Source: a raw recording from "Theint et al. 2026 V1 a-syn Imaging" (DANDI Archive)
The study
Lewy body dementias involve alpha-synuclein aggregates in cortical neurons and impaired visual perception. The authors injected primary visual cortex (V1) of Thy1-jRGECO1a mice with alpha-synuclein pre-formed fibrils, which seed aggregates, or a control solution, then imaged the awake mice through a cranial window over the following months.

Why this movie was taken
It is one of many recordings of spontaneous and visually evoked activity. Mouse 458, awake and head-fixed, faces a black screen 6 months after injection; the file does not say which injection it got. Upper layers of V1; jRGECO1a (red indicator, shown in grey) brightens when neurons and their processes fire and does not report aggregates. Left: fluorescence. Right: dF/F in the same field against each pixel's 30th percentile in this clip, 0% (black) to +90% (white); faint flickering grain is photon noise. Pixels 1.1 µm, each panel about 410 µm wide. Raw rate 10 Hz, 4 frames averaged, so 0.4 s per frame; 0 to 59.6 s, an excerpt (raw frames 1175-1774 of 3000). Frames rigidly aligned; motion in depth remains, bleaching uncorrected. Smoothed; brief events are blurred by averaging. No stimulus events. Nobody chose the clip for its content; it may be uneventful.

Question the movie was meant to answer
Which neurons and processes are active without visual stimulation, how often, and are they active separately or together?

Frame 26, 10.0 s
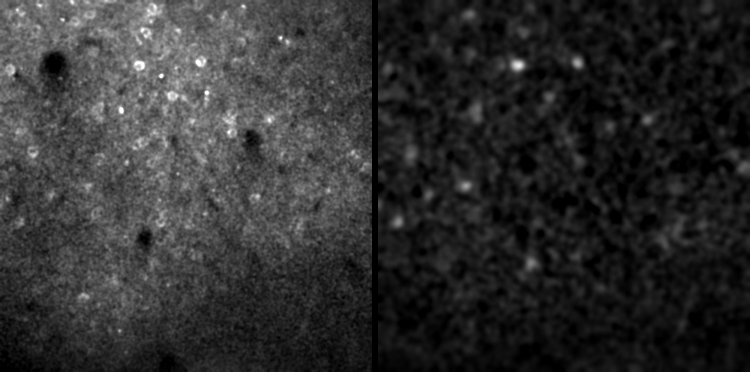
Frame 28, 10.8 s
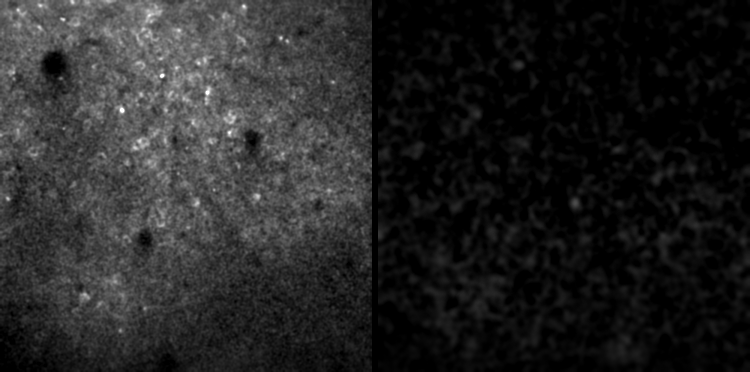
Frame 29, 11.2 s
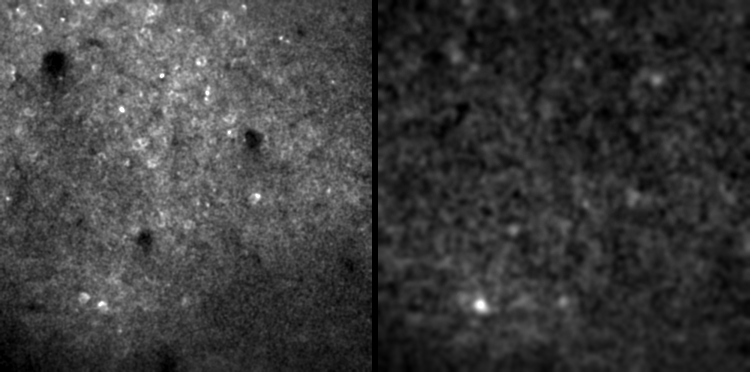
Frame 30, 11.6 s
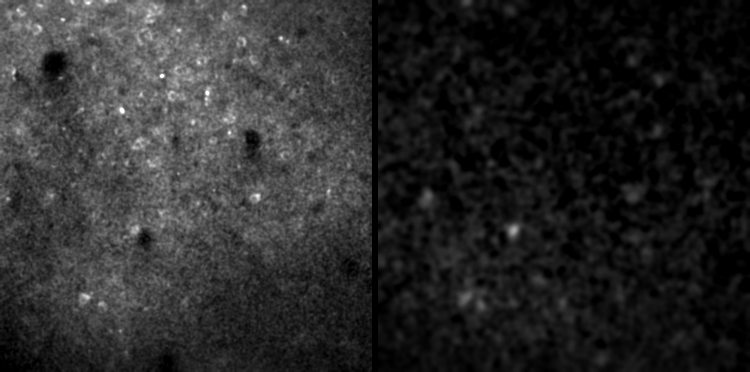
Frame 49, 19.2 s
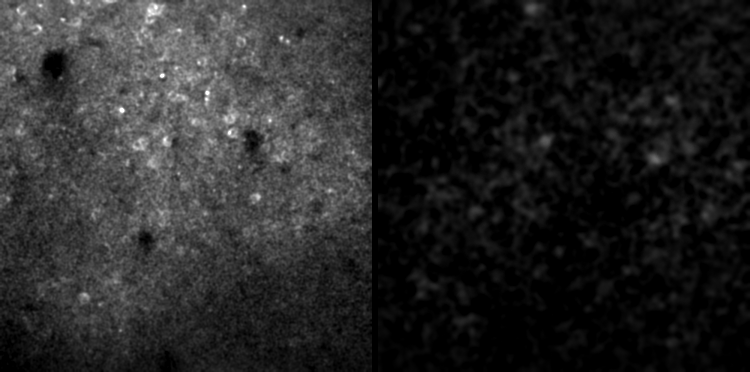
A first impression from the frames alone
One neighbouring pair lights together repeatedly while most cells fire separately. Seen: the same two positions are raised together at 8.0-8.4 s (upper strong, lower weak), 13.6 s and 35.2 s, and faintly at 32.0 s. The notes treated these as unrelated events. The upper soma also appears alone at 47.6 and 53.2 s and bright at 36.8-37.2 s while the tissue was displaced; the lower one is weakly raised alone at 34.0 s. The changing ratio and solo events argue against pure spill-over of light. Low neuropil at 8.4, 13.6 and 35.2 s argues against a field-wide rise. The summary gives a mean pairwise correlation of only 0.015, and the two cells beside the central vessel, about 22 µm apart, burst at different times. Inference: this pair may share input or be connected. The upper cell also belongs among the busiest cells, which the summary missed.

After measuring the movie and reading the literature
Two neighbouring cells sometimes fire together, mostly apart
Two neighbouring nerve cells in a mouse's visual cortex brightened together at three or four moments in a minute but fired apart more often, and many pairs of equally active but distant cells matched as well, so nothing here marks this pair as special.

What speaks against the claim comes first. The test that it needs, the same pair over all 3000 raw frames or in another session, could not be run: only this 60 s excerpt is supplied, and neither same-mouse movie opened could be matched to this field. The test that could be run, comparison with equally active pairs, came out against it. Of 435 pairs among the 30 most active sites, 29 are correlated at least as strongly, 28 of them more than 40 µm apart, and 15 share at least three same-frame peaks.

What is seen is real. Two separate rings 18.5 µm apart brighten together at 8.0, 13.6 and 35.2 s, with a weaker joint rise at 29.6 s that the reader missed. The tissue between them stays near baseline at 13.6 and 35.2 s, and neuropil is low at all three, so light spread and a field-wide rise are poor explanations. The reported 32.0 s event is below threshold.

The pairing is loose: 3 of the upper cell's 9 peaks and 3 of the lower's 7 are shared. The upper fires alone from 43 to 46 s, and the lower alone at 26.0 and 41.2 s.

Measured against its own time-shifted copies the pair is unusual: 0 of 141 shifts reach its correlation of 0.345, and three same-frame peaks compare with 0.4 expected (P=0.007). Allowing one frame of slack, P is 0.12. It ranks 6th of 240 neighbouring pairs, and some neighbouring pair reaches this value in 33% of shuffles.

As a class, pairs 14-24 µm apart have a slightly raised mean correlation (0.034-0.052) in five of five movies. Strong pairs are in excess in four of five, not in this mouse's 5-month movie (P=0.13). Residual optical overlap may add to this.

That class is known: in awake mouse V1 the strongest spontaneous correlations are between close cells, with a weak decline over distance (PMC4338011). Nothing is left as new. The source preprint could not be read.

Could processing produce it? Averaging four frames into 0.4 s cannot invent the rises but can merge events up to 0.4 s apart, and the 60 s excerpt leaves only three or four joint events. Depth motion remains: the lower cell's trace follows frame similarity (-0.42), and its 26.0 and 29.6 s events fall on dips, though the three main ones do not.

Shared input or connection is untested, and treatment is unknown. The remark that the upper cell is among the busiest holds: third of 241 sites by mean signal, which itself explains much of the apparent pairing.

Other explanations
Ordinary distance-dependent coupling of close neighbours: about 20%. For: mean r at 14-24 µm 0.034-0.052 against about 0 for permuted positions in 5 of 5 movies. Against: mean effect is tiny, strong pairs are in excess in only 4 of 5, and residual optical overlap may contribute (part of the excess is at 14-18 µm).
Pure chance after selection: about 13%. For: 3-4 events in 60 s; ±1 frame P=0.12; search-corrected P=0.33; 6 of 240 neighbouring pairs share at least 3 events against 1.9 expected (95th percentile 4). Against: own-shift and same-frame tests.
Spill-over, neuropil or depth motion: about 5%. For: both traces rise with neuropil (0.28, 0.31), the lower follows frame similarity (-0.42), and its 26.0 and 29.6 s events fall on similarity dips. Against: trough between cells, solo bursts, low neuropil, similarity 0.82-0.83 at the joint frames against median 0.84, r 0.33 in the 112 steadiest frames.
Specific connection or private shared input: about 2%; cannot be tested at 0.4 s per frame. Effect of fibrils: cannot be tested; treatment unknown.

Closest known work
Nearest: PMC4338011 (passages read), two-photon imaging of layer 2/3 in awake and anaesthetised mouse V1. Same: awake spontaneous mean r 0.023, strongest correlations between close cells, weak decline with distance (r -0.061, 26,350 pairs). Differs: OGB dye, no synuclein, population statistics rather than one pair. Nothing is left as new except the identity of this pair.
PMC4725109 (passages read): anaesthetised cat V1, electrode arrays. Same: correlations commonly fall with distance and are larger in active pairs, the latter fitting a check. Differs: species, spacing at least 400 µm, weaker distance dependence in spontaneous activity.
PMC8643497 (passages read): fibril-seeded mice, somatosensory cortex. Same: pairwise calcium correlations against circular shifts. Differs: increase only during whisking, none at rest.
PMC11981947 and PMC10054929 (not opened; abstracts): similarly responding neurons are more likely connected; a lead only.

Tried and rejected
Halo or spill-over: rejected for the main events by profiles and solo events. Field-wide rise: rejected by neuropil values. Lateral motion: residual shifts at most 0.4 px. First pair-ranking script failed because automatic centres put the pair outside the distance band; rerun with hand-set centres. The circular-shift comparison of neighbours in a check was replaced by position permutation, because shifting also removes coupling shared with distant cells. Following the pair into other sessions: fields could not be matched. Fixed lag: best lag zero, resolution 0.4 s. Saturation: 63 upper-cell pixels clipped at 8.0 s, which lowers the peak without creating coincidence.

